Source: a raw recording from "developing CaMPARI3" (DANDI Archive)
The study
CaMPARI is a fluorescent calcium sensor that violet light converts permanently from green to red while calcium is high. It also dims reversibly when it binds calcium, the opposite sign to GCaMP. The authors expressed CaMPARI1 and candidate variants in mice and compared them by two-photon imaging of living visual cortex.

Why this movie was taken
It is one of many recordings testing variants. Mouse phpV9-3 (P60, sex not recorded) received CaMPARI1 variant 9 by retro-orbital PHP.N virus. Visual cortex, 160 µm deep by the recording's name, 950 nm, during visual stimulation of unstored type and timing. Left: fluorescence. Right: the same area, with the fall below each pixel's 85th percentile in the clip, in noise units, from 1 (black) to 18 (white). The clip runs 0 to 59.6 s, 150 frames, 12 raw frames averaged in each (about 0.4 s apart), from the start of a longer recording. It is a 172x172 px crop, smoothed, with fixed contrast; scale not recorded. Crop and excerpt were chosen with the authors' activity traces, so are not a random sample. Motion and bleaching are uncorrected; noise, movement, bleaching, stray light or vessel shadows can also show. Structures are not labelled.

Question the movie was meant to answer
Does this variant's fluorescence change in living cortex during the recording, and if so where, when and for how long?

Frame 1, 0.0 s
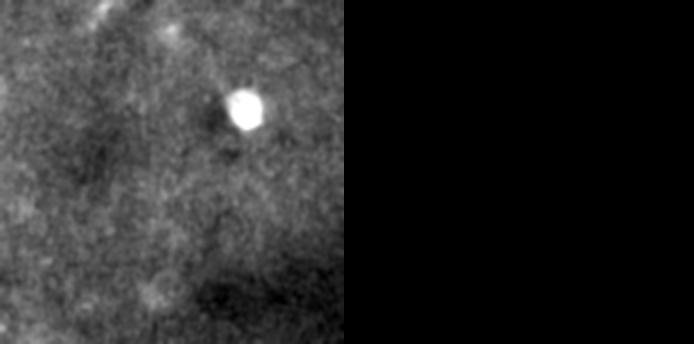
This is layer 2/3, most likely, of a living mouse's visual cortex, where neurons carrying CaMPARI1 variant 9 sit in a mesh of dendrites and axons. When a neuron fires, voltage-gated channels admit calcium; the sensor's calmodulin binds it and the fluorescence falls, then recovers as pumps and buffers clear the calcium. A burst of spikes should therefore appear as a dip. Violet light would be needed to convert the sensor permanently, and none is mentioned for this clip, so only the reversible dimming is being tested, while the animal sees visual stimuli.

One compact, strongly labelled cell body dominates the field, with a faint process, probably a dendrite, leaving it toward a dimmer spot. Its brightness could mean high sensor expression, low resting calcium, or both, and a single frame cannot separate them. The other cells and the surrounding neuropil are much weaker, as expected if systemic virus delivers uneven doses. The dark band beyond the cell is probably a blood vessel or its shadow.

At this moment the dimming map is empty, including over the bright cell, so no structure is detectably below its own high-fluorescence reference. That fits calcium near its resting level, although slow bleaching would also make early frames the brightest.

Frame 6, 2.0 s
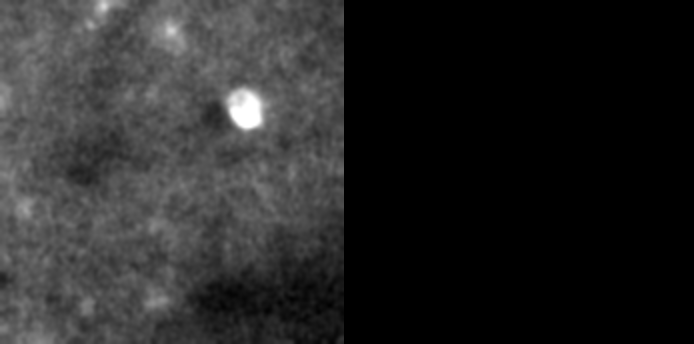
The neurons show no clear calcium response in these 2 s. The dimming map stays empty, but that is weak evidence: the bright soma starts unusually bright, so it could lose signal and still sit above its reference, and most of it is clipped in the fluorescence view.

What does change is a slow loss of signal across the whole field. The neuropil falls by about 3%, and over the same seconds a small, less bright patch appears at one edge of the soma. The patch is probably the soma's dimmest part, perhaps nucleus, dropping below the display's ceiling as everything fades, since CaMPARI is usually kept out of nuclei by an export signal. Bleaching or settling of the sensor under the laser would produce such a general fade; raised calcium throughout the neuropil would too, but nothing here singles it out.

The tissue barely moves sideways, and the bright structure at the field's margin keeps its streak and neighbouring spot. The faint process beside the soma does lose contrast, so a small change in depth, or a loss of signal in the process itself, remains possible.

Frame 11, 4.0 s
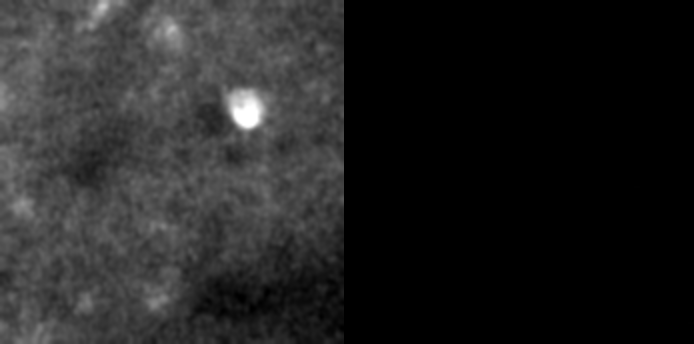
The bright neuron keeps losing signal along with the tissue around it, so this still looks more like a field-wide fade than a response of its own. The neuropil drops another 5% or so, while the less bright patch in the soma widens until much of that half is grey. The opposite half stays saturated, which makes the loss look one-sided: a brighter region can dim just as much and still sit above the display's ceiling. The uneven pattern therefore need not mean that the cell is sliding through the focal plane, although a dimmer nucleus on that side would explain why it emerges first.

The soma, the small dark hollow beside it, possibly an unlabelled cell or capillary, and the spots at the field's margin stay in place, so large drift is unlikely; a small change in depth cannot be excluded.

The empty dimming map does not rule out calcium. A fall from an unusually bright start can remain above the 85th-percentile reference. Bleaching or settling of the sensor under the laser fits the slow, shared decline best, but a gentle calcium rise in the soma could be hidden within it.

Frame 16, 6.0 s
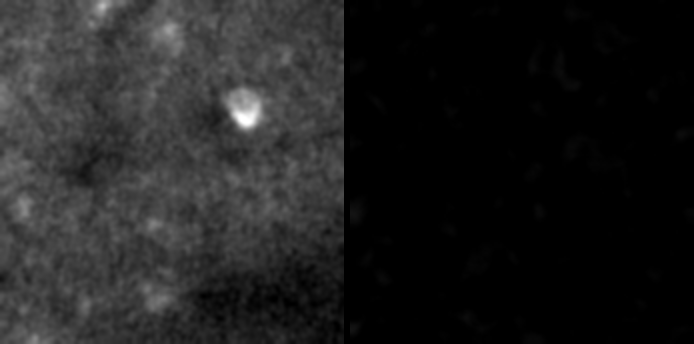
The bright neuron now dims faster than the fading tissue around it, so its first calcium rise may begin at about 4 s. The soma's dimmer half loses signal abruptly between 4.0 and 5.2 s, several times faster than during the previous 2 s, then more slowly. The neuropil also steps down by about 4%, far less than the soma, so a shared fade cannot account for all of the change. A spike burst opening calcium channels would produce such an onset; local movement in depth remains a weaker rival, because the cell stays in place.

The soma now shows a rounded, dimmer interior, probably the nucleus, with a thin brighter rim on one side and a thick crescent on the other, probably the bulk of the perinuclear cytoplasm. The crescent is still near the display's ceiling, so its own loss is only partly visible.

The dimming map leaves the soma unmarked, which means only that it remains near or above its 85th-percentile level. From about 4.8 s faint specks appear across the neuropil and shift between frames. They follow no cell, so they look like noise as the whole field dims, rather than synaptic or dendritic calcium.

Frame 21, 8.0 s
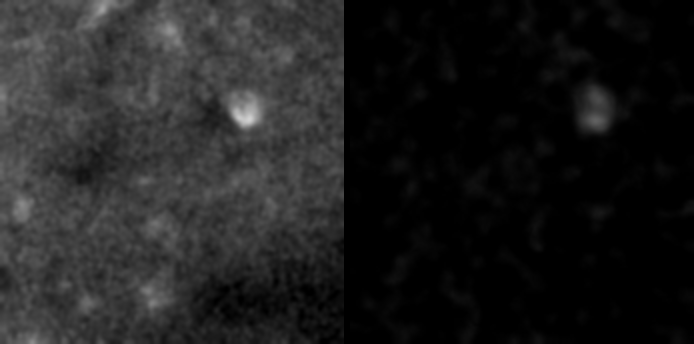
The bright neuron now gives the first cell-shaped dimming signal, as expected if calcium is raised in its soma. The signal is barely detectable at 6.4 s, outlines the soma by 6.8 s and strengthens through 8.0 s, covering both the thick crescent and the dimmer interior. The fall itself began at about 4 s; the map picks it up late because the soma started well above its reference. After easing near 5.2 s the decline quickens again around 6 s, now including the crescent, while the soma stays in place. Repeated firing that loads calcium faster than pumps clear it could produce this two-step build-up, as could slow sensor kinetics.

Timing also argues against steady one-way loss: the 85th-percentile reference implies brighter signal in about 15% of the clip, roughly 9 s, yet the soma is already below it before then. Some later brightening is therefore expected.

Slight drift remains a rival, since the marginal spot stretches into a streak. However, the neuropil falls by only about 2% over these seconds and most other structures show weak, patchy dimming, so general bleaching or shadowing is less likely.

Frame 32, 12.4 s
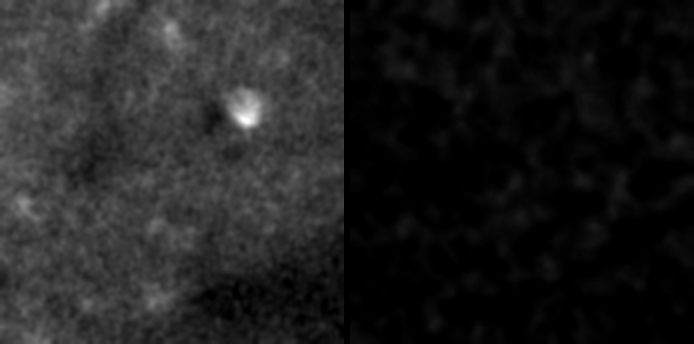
The bright neuron's dimming reverses, as it would if firing eased and pumps and buffers cleared calcium, releasing it from the sensor. The dimming signal shrinks by 8.8 s and is essentially gone by 9.6 s, and the soma is brightest near 10.4–10.8 s. Counted from the start of the fall near 4 s, the episode lasts about 6 s, rather longer than the map alone suggests. The recovery rules out bleaching or permanent conversion as the sole cause of the dip, although the soma does not regain its very bright starting level, so some lasting loss probably occurred too.

The faint process beside the soma returns as it brightens, then fades again by 12.4 s. That fits calcium leaving and re-entering a connected dendrite, but also the focal plane sliding back and forth.

At 12.4 s weak dimming spreads across the neuropil, which has begun one of its fastest falls. The soma looks spared in the map but is not: its fluorescence is already dropping steeply and has only just reached its reference. A second response is probably beginning in the cell and, weakly, in the tissue around it.

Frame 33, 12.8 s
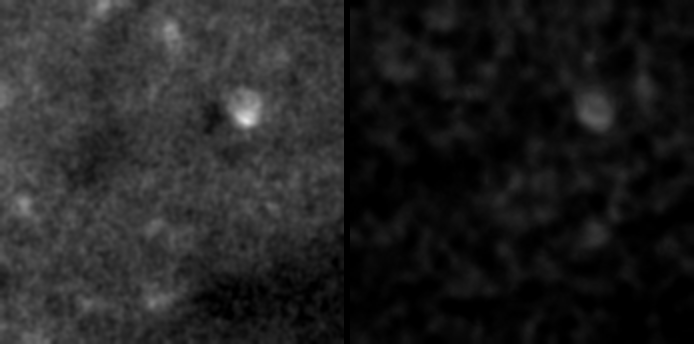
The bright neuron probably begins a second calcium rise, and this one starts much faster than the first. Its soma goes from at most a trace of dimming at 12.4 s to a clear cell-shaped signal one frame later, about a third of the way up the map's scale, whereas the earlier episode built over more than a second. Calcium entering during a spike burst and binding the sensor could do this within 0.4 s. The soma had already been fading from its 10.8 s peak, however, so the map's threshold exaggerates how abrupt the onset is.

The dimming covers the soma but is strongest along the thick crescent and one flank and weaker inside, as expected if sensor-rich cytoplasm surrounds a sensor-poor nucleus. The cell hardly shifts sideways, so lateral movement alone is unlikely; a jump in depth is not excluded. The neuropil's patchy dimming also strengthens slightly, suggesting a small field-wide contribution. Whether the somatic dip persists will matter more than this single frame.

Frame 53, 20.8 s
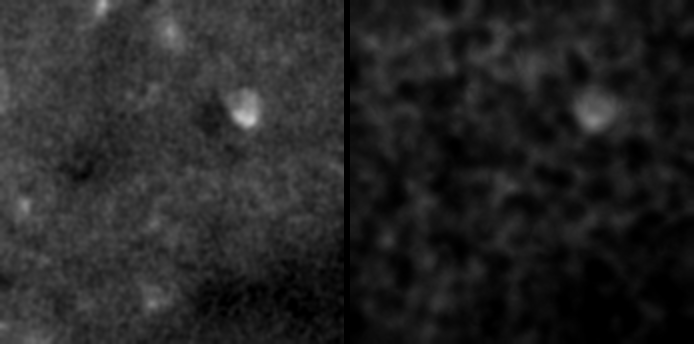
The bright neuron completes a large, reversible calcium response, the strongest so far. By 14.0–14.4 s its soma has lost roughly 70% of its brightness above the surrounding neuropil, and its dimming reaches the top of the map's scale. The dip is still deep at 15.6 s, eases steadily through 16.8 s, leaves a trace at 18.0 s and is gone by 19.6 s, when the soma is bright again. The fall takes about 2 s from its start near 12 s and recovery about 5 s, as expected if a spike burst loads calcium quickly and continued firing, slow clearance or slow release from the sensor prolongs the dip. Recovery nearly to the earlier peak excludes bleaching or permanent conversion as its main cause.

The neuropil also falls, by about 6%, and reaches its low a little before the soma. That is far too small to explain the somatic loss, and the soma, its adjacent hollow and the neighbouring spots stay in place, so drift is unlikely too.

At 20.8 s the soma is dimming again, having lost much more than the neuropil, which has dropped at the same time. A third calcium rise is therefore probably under way, about 8 s after the second began.

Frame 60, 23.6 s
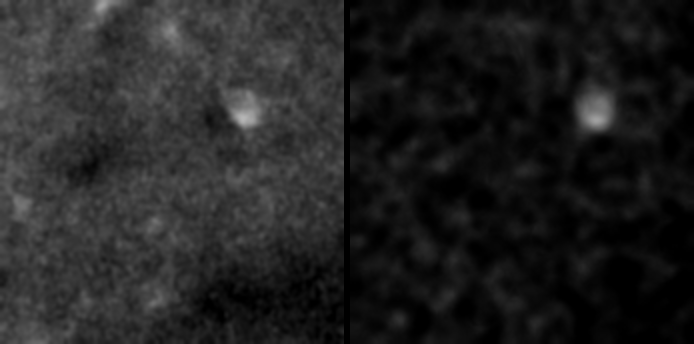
The bright neuron goes through its third calcium rise, now clearly stronger than anything in the tissue around it. Its somatic dimming grows sharply by 21.2 s and peaks near the top of the map's scale at 21.6 s, less than 2 s after the fall began. The dip is strongest along the thick crescent, as expected where more sensor-filled cytoplasm is available to dim.

The neuropil's patchy dimming peaks at about 21.2 s, slightly ahead of the soma, and eases by only about half by 22.4 s. A field-wide change or shared calcium in axons and dendrites may therefore have added to the onset, but the soma's loss is several times larger and cannot be borrowed from its surroundings.

Recovery is only partial: the signal drops noticeably between 21.6 and 22.4 s, then both soma and neuropil stall, the soma at about half the peak strength shown by the map or somewhat more. A plateau shared by cell and neuropil suggests lasting input to the local network or a lasting field-wide change, rather than slow sensor release alone, which would keep easing. The soma's outline and a distant marginal spot also shift slightly, so drift may contribute to this tail.

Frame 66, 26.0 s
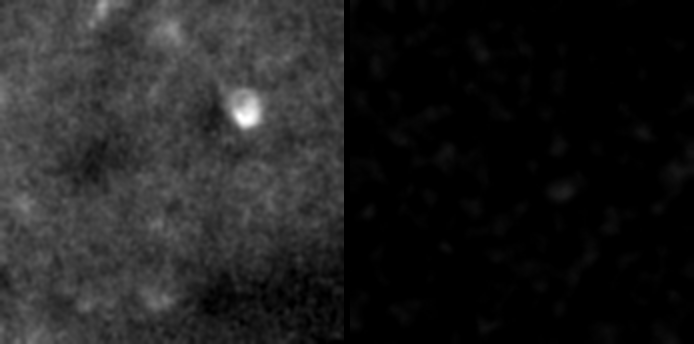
The bright neuron finishes its third calcium response, probably because firing eases and pumps and buffers clear calcium faster than it enters. Its somatic dimming barely changes until 24.0 s, then falls steadily, leaves a trace at 25.2 s and is gone by 26.0 s, so the episode lasted about 6 s from the start of the fall. By 26.0 s the soma is strongly bright again, as bright as after the first dip, which excludes bleaching or permanent conversion as the main cause here too.

Recovery speeds up after the slow tail, whereas a single slow unbinding step should decelerate. Renewed or continued firing that held calcium up and then stopped now seems the better explanation for the tail. The neuropil leaves its own plateau at the same time and regains about 3 to 4%, so cell and network may share a lasting input that ends together, or a field-wide change may shape both. It is too small to account for the somatic recovery.

The last trace lies along the crescent, and the re-brightened soma again shows a bright cytoplasmic band around a dimmer, probably nuclear, interior.

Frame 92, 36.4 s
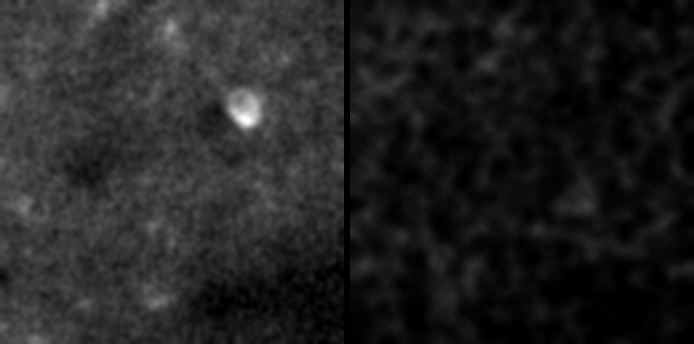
The bright neuron goes through a fourth large, reversible calcium response, again probably driven by a burst of spikes. Its soma is bright at 27.6 s, begins to fall by 28.4 s, is strongly dimmed by 29.6 s, deepest near the top of the map's scale at 30.4–30.8 s, about half recovered by 33.2 s and back to its bright level by about 35.6 s. The crescent dims most, while the cell and its adjacent hollow stay in place, so drift is unlikely. The last three onsets fall very regularly, about 8 s apart, as they would if a repeating visual stimulus paced them; its timing was not stored.

The neuropil dims with the same rhythm. It falls about 7%, reaches its low at 29.2 s and eases slightly as the soma deepens. Its dimming largely spares the dark, vessel-like band, which argues against a change in stray light. Regular recurrence just ahead of the somatic onsets makes shared calcium in axons and dendrites, or altered blood absorption, more plausible than movement.

At 36.4 s weak neuropil dimming returns, again 8 s later. The soma is scarcely marked in the map, but its fluorescence has already started to fall.

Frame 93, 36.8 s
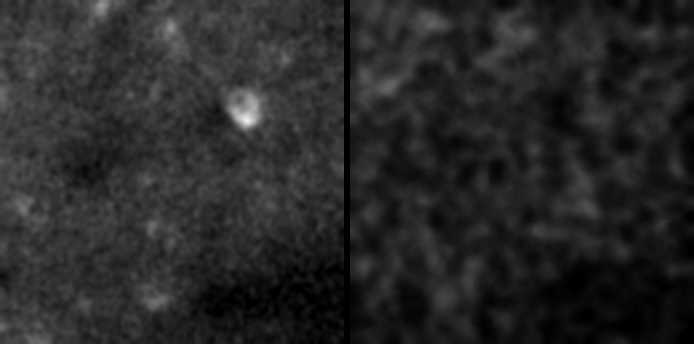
The neuropil dims broadly within 0.4 s, as it would if many labelled axons and dendrites took up calcium together. Its dimming roughly doubles but stays low on the map's scale, and it is weaker in the hollow beside the bright neuron and in the vessel-like band. Both are dark, probably sensor-poor places with little signal to lose. A field-wide drop in excitation, or absorption by blood, would therefore affect them little too, so this pattern does not identify calcium as the cause.

The bright neuron now shows a faint patch of dimming over its soma, where the map was almost empty at 36.4 s, and its interior looks slightly darker. The patch is hardly stronger than the neuropil's, but the map understates the change because the soma began above its reference. Its fluorescence has fallen about 11% since 36.0 s, nearly twice the neuropil's fall. A fifth calcium rise is therefore probably starting, about 8 s after the fourth. The neuropil's fall again precedes the soma's by about one frame, as at 12.4 s, which would fit network input arriving just before the cell's own spikes accumulate calcium, or a field-wide change coming first.

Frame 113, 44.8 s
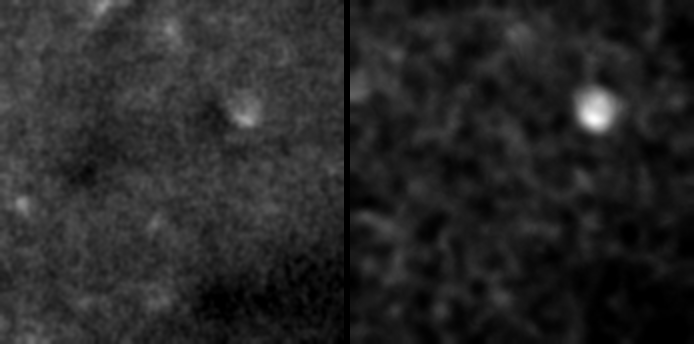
The bright neuron makes its fifth calcium rise, then runs into a sixth before fully recovering. By 38.0 s its somatic dimming far outgrows the neuropil's, so the field-wide fall alone cannot explain it. It is deepest near 38.8 s, still strong at 39.6 s, and weakest at about 41.2 s without clearing. The neuropil has regained only about half of its own loss by then, so a small field-wide share may remain in the soma; residual calcium, weak continued firing or slow release from the sensor could supply the rest.

The sixth response builds in two steps. The soma dims from about 41.6 to 42.8 s, eases slightly by 43.6 s, then falls again to near the top of the map's scale at 44.8 s, as the crescent fades in place. The second step comes about 8 s after the previous onset and keeps the earlier rhythm, whereas the first is early. Two bursts adding to uncleared calcium would fit, with the extra one perhaps spontaneous or evoked by another phase of the stimulus.

The spot toward which the faint process points also dims at 39.6 s and re-brightens at 40.8 s, possibly a connected dendrite sharing the calcium rise, though movement in depth could mimic this.

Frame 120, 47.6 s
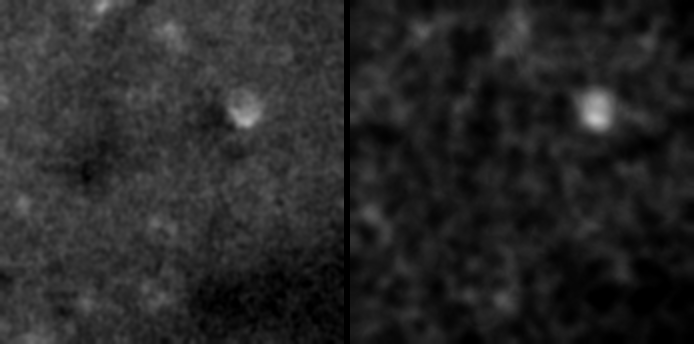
The bright neuron only partly recovers from its sixth calcium response, probably because continued firing or slow clearance keeps calcium bound to the sensor. Its somatic dimming eases from the top of the map's scale at 44.8 s to somewhat over half by 46.4–46.8 s, as the crescent re-brightens around the darker, probably nuclear, interior. It then stalls and deepens slightly by 47.6 s.

That late turn is ambiguous. The neuropil falls by about 2% between 46.4 and 47.6 s, so a small field-wide change may contribute, although a further weak burst would do the same, with network activity rising around it. The neuropil had partly recovered by 46.4 s while the somatic dip remained several times larger, so field-wide change cannot explain most of what persisted.

Earlier dips cleared, or nearly so, within about 5 to 6 s; this one leaves much more behind. Calcium building up across closely spaced bursts would fit, but a distant marginal spot fades and the dimmed somatic area narrows, so drift in depth may add to it. Without full recovery, bleaching cannot be excluded as a minor part either.

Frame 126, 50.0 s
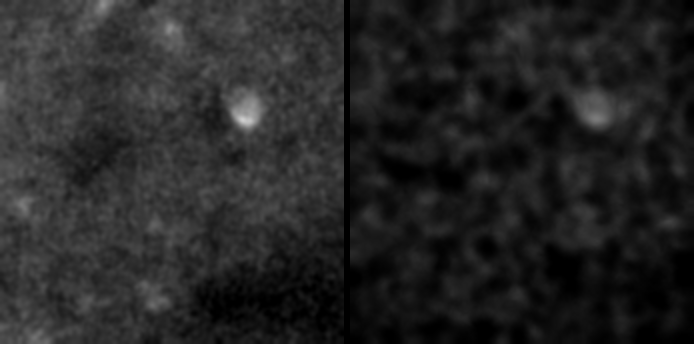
The bright neuron largely clears its sixth calcium response, then probably begins a seventh. Its somatic dimming stays strong until 48.0 s, drops sharply by 48.4 s and is only a trace along the crescent by 49.2 s, as the soma re-brightens. If calcium drives this, the sensor can release much of it within about 1.5 s, so the preceding plateau more likely reflects continued firing than slow release. The soma's new peak is about 10% below those after the second to fourth responses, so some bleaching, uncleared calcium or a slight change in depth may hold it down, but most of the dip was reversible.

The dip returns faintly at 49.6 s and is clear by 50.0 s, strongest along the crescent. This onset comes about 8 s after the sixth response's early step and falls between the beats of the earlier 8 s rhythm, as if a second burst now occurs in each cycle; two such events are too few to be sure. A thin, weak line of dimming also points toward the soma, possibly a dendrite or axon, but it is close to noise.

The neuropil brightens and then dims over the same seconds, and a dark patch elsewhere changes shape, so field-wide change or slight drift may sharpen both phases. The soma's larger swings still favour a cellular response.

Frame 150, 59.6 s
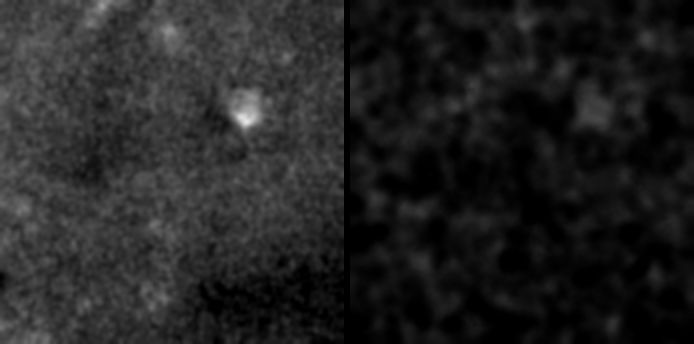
The bright neuron completes its seventh response, a weaker but prolonged one, as sparser firing renewed before calcium cleared might produce. Its somatic dimming is strongest at 50.4–50.8 s and eases through 52.4 s. It then deepens slightly to 53.6 s, as the neuropil falls again, 8 s after its previous beat near 44 s. The soma then lingers near this level until about 55 s, leaves a trace at 56.4 s and is faintest at 57.2–57.6 s, when the crescent is bright again. The neuropil had quietened at 51.6 s while the soma stayed dim, so a field-wide fall cannot explain the whole dip.

The spot toward which the faint process points also dims, most clearly at 54.8 s, as the soma begins to recover. Across the clip the spot broadly follows the soma's dips, so a connected dendrite remains possible, as does a separate cell driven by the same input or movement in depth.

From 57.6 to 58.4 s the soma dims again and stays modestly dim to the end, with a smaller fall in the neuropil, so an eighth, weak calcium rise is probably beginning. Overall, repeated reversible dips in one neuron, most lasting about 5 to 8 s, support variant 9 reporting calcium, without independent spike recording to confirm it.

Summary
CaMPARI1 variant 9 loses fluorescence when it binds calcium, so spiking that opens voltage-gated calcium channels should darken a neuron until pumps and buffers clear the calcium. One strongly labelled neuron dominates this field, probably in layer 2/3. For the first 4 s the whole field fades, probably as the sensor bleaches or settles under the laser. The soma's first dip begins at about 4 s, partly hidden by display clipping, and recovers by about 10 s. It then dims strongly at about 12–19 s, at 20–26 s with a plateau, and strongly at 28–35 s. Later responses are less separate: one from 36 s recovers only partly by 41 s, a two-step response runs from 41.6 to 49 s, and a weaker, prolonged one from 49.6 to about 57 s. An eighth probably begins near 58 s. The neuropil dims by about 6–7% at each of the four onsets from 12 to 36 s, slightly ahead of the soma, and more weakly later. The soma falls much further. Continued firing probably explains the plateaus.

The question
Yes, fluorescence changes, mainly in this one soma and most strongly along its cytoplasmic crescent. Seven dips last roughly 5–8 s. The deepest, at about 14.4 and 30.8 s, remove some 65–70% of the soma's brightness above its surroundings; 10.4, 19.6, 26.0 and 35.6 s show recovery. The kymograph separates most episodes, and their reversibility rules out bleaching or permanent conversion as their main cause. A fall in excitation or blood absorption shared with the neuropil is far too small to explain them, and sideways movement is slight, though depth was not measured. The movie answers where and when clearly for this cell, but only partly whether calcium is responsible: no spikes were recorded. One selected cell cannot rank the variant.

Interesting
1. The soma's steepest falls at 12.6, 20.6, 28.6 and 36.6 s are 8 s apart, and the field's falls, from 4.2 s, keep that beat more weakly to about 52 s. A second recording of the same mouse, 40 µm shallower and also shown from its first frame, falls at nearly the same times after its start. That points to a stimulus or other cycle locked to the recording rather than a free-running cortical rhythm. A published CaMPARI1 study using the same excitation wavelength showed gratings for 4 s followed by 4 or 8 s of grey (PMC9871923), so a grating every 8 s is a good guess. I am confident of the period, fairly confident of stimulus pacing. Logged or jittered stimuli, and recordings in darkness, would test it.

2. The neuropil's fall leads the soma's by about 0.4 s, roughly one frame. In mouse visual cortex, neuropil calcium responds to gratings more reliably than nearby cell bodies (PMC5519560), so shared input to axons and dendrites fits. But gratings also lower the two-photon signal of calcium-insensitive GFP, mostly through blood absorption (PMC12119086). Confidence in a calcium origin for the neuropil signal is low. A calcium-insensitive second fluorophore, with motion tracking, would separate these.

3. Later responses are shallower and less separate, and from about 41 s the soma also dims between the beats, near 42, 49.6 and 58 s. Adaptation, different stimuli, spontaneous bursts or a lasting calcium load could be involved. Confidence is low, because the soma's peaks also decline by about 10%. Repeating identical stimuli during simultaneous cell-attached recording, and measuring fractional change, would test whether spiking itself changes.

